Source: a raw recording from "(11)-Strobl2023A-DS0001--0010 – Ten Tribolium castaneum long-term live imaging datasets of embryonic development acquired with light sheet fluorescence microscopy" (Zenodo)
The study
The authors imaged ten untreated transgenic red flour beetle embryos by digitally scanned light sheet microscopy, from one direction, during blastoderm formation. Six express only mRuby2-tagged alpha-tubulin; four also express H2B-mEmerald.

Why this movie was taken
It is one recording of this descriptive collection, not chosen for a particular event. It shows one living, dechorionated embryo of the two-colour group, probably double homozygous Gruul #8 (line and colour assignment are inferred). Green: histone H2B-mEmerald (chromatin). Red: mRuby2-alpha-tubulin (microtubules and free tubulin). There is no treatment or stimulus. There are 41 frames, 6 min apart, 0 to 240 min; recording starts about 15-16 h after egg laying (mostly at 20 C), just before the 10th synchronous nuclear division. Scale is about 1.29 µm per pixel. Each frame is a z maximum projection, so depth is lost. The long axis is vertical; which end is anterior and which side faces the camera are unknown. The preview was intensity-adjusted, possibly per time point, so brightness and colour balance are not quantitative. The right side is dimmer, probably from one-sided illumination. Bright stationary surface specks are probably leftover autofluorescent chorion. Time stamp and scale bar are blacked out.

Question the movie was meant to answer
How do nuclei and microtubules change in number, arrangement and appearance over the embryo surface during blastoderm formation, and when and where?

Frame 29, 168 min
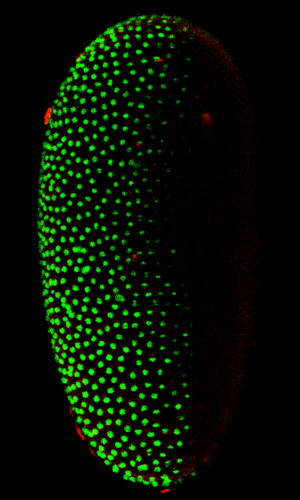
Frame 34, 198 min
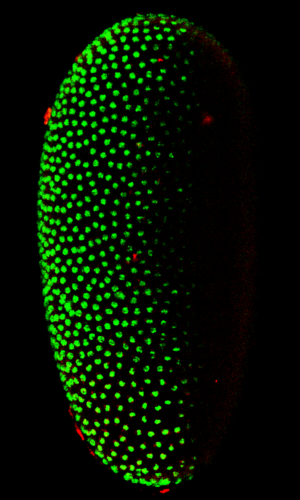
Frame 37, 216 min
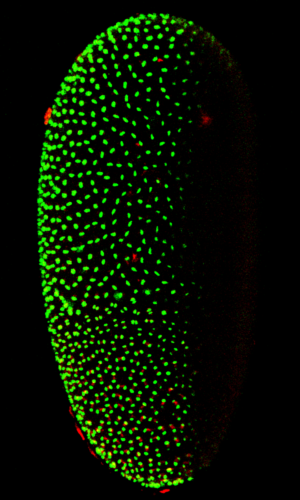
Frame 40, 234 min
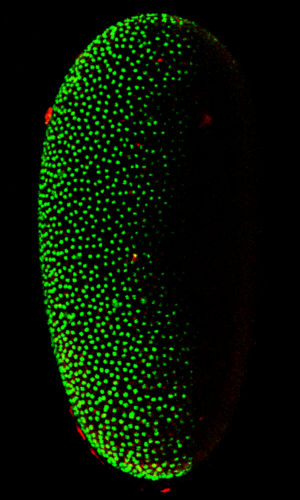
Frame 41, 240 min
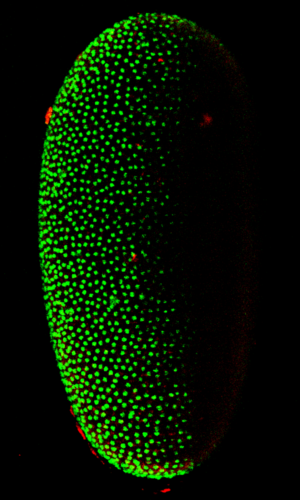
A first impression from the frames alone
The fourth division opens a second, separate anaphase zone while the main wave slows. In the frames: earlier divisions rise from the lower pole and cross about 40% of the embryo in under 6 min. In the fourth, the front sits just below mid-embryo at 216 min. By 222 min sister pairs also appear in the upper quarter, with mostly single plates between the two zones, and all have split by 228 min. Known: mitotic waves spread through coupled Cdk1 activity, and in Drosophila they slow in later cycles. Inference: as the wave slows, local differences in cell-cycle timing show up as independent foci, so the lower pole is probably not a unique pacemaker. Density, local Cdk1 regulators or temperature could set the second focus.

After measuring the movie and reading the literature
Beetle embryo's last division wave shows two zones
In one of four beetle embryos, the last recorded wave of nuclear divisions rose slowly from one end while a second patch of dividing nuclei, separated by later ones, appeared nearer the other end; the cause and what happened on the unseen side were not tested.

In the syncytial beetle egg, surface nuclei divide in waves. The first reader saw the last recorded wave of DS0008 open a second anaphase zone. That is there, in 1 of 4 embryos. At 210 and 216 min separated chromosome sets climb from just inside the lower pole to just below mid-embryo. At 222 min the front is at y 200-260, and 32 sister pairs fill a band at y 90-150, against 2 in the gap and 4 in the top cap (seen). Object counts in the band rise 50, 85, 102, so the divisions are real. One frame later everything has split. The gap lags by under 6 min, many of its nuclei being dumbbells already, and the zone is interior, not polar.

What cannot be tested comes first in judging the meaning. There is no view of the far side, so one connected front, hidden by the one-sided projection, is a real rival; the absence of a left-right gradient (42 pairs) is weak evidence. Six-minute sampling could also make a shallow timing difference look like two zones. Nothing measures Cdk1 or temperature.

One test went against the reading: upper nuclei were no more compact or plate-like than gap nuclei in any of the four frames before, and if anything less. So no early mitotic entry is seen.

The wave is slower than before, about 18-21 um/min, against at least about 58 um/min at 48-54 min if a single front did that (inference). In this embryo's earlier divisions separation falls upward or is flat, but a few top nuclei at 48 min scored as pairs, so the contrast is not clean.

None of the three other embryos shows a clear second zone by eye. Two hints in the numbers, DS0010 at 30 min and DS0009 at 198 min, rest on few nuclei and were not checked further; the DS0010 hint would speak against confinement to the last wave. Start sites differ: lower half in DS0010, mid-embryo in DS0007, upper half in DS0009, with mounting unknown. In these four embryos the start is therefore not always at the lower end or at a pole.

The source paper names the waves without describing their origins in the passages read. Fly embryos have two fronts from opposite poles, slowing with cycle; frog extracts show competing interior and edge pacemakers. What is left as possibly new is the interior position in a beetle, in a single embryo; mechanism and independence are untested.

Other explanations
1) One front that came round the unseen side, or a front started there: about 30%. For: only part of the surface is seen. Against, weakly: no left-right gradient of sister separation in the zone (42 pairs, rho -0.01, p 0.94), a test with little power at 6 min and about 4 px separation; column-wise gap depth shows no consistent left-right trend.
2) Nearly simultaneous upper half with a shallow timing profile, caught at one moment by 6 min sampling: about 15%, overlapping the main explanation. For: the lag is under one frame, only one frame shows it, and the 120 min division was already flat there. Against: band, gap and cap are coherent in both x halves.
3) Overlapping neighbours or segmentation error: under 3%; counts double and the upper zone gives only 0-1 pairs in frames 36, 37 and 39.
4) Projection, curvature, dim side or display scaling: under 3% for the pairs themselves. A maximum projection of one face could not create doublings that persist, and the gap lies in the bright strip. But projection from one side hides the far surface, so it could make one connected front look like two (rival 1).
5) Ordinary second polar wave as in the fly: not as stated, since the cap is later than the zone; a start just inside the pole remains similar.

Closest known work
Nearest: PMC3813724 (opened in passages), Drosophila: two mitotic wavefronts, one from each pole, not necessarily starting together, slowing with cycle. Same: two fronts, slowing. Left as new: a beetle, and a second zone lying inside the surface, below a later cap, in one embryo.
PMC8641897 (opened in passages), Drosophila: waves usually start from both poles; a single wave in some embryos; low density proposed to set the start. Differs: poles first.
PMC7314552 (opened in passages), Xenopus extracts and models: interior and boundary pacemakers can coexist and compete. Same idea, no embryo.
PMC9259616 (opened in passages), cricket: cycle length varies with local density; asynchronous, no two-front pattern in what I read.
PMC12705995 (opened in passages), Tribolium: one embryo with an 'atypical proliferation pattern' in the 12th wave; relation cannot be told.
PMC3616919 (abstract only): fly waves initiate at the poles. PMC3930475 was not in the open collection.

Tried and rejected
A first detector over-split nuclei and was replaced. Earlier compaction in the upper zone: not found, the sign is if anything opposite. Left-right gradient: none. Density: no obvious feature. DS0009 frame 5: rise of separation towards the lower pole not significant (rho 0.12, p 0.52). Not run: zoomed check of the hints in DS0010 frame 6, DS0009 frame 34 and DS0008 frame 9 (noticed when rechecking the numbers), and single-colour movies. Limb bands, including scattered high pair fractions at the extreme poles in DS0007 and DS0009, were set aside as unresolved. My earlier wording that the gap is shallower at left is not borne out by the columns of a check and is dropped.

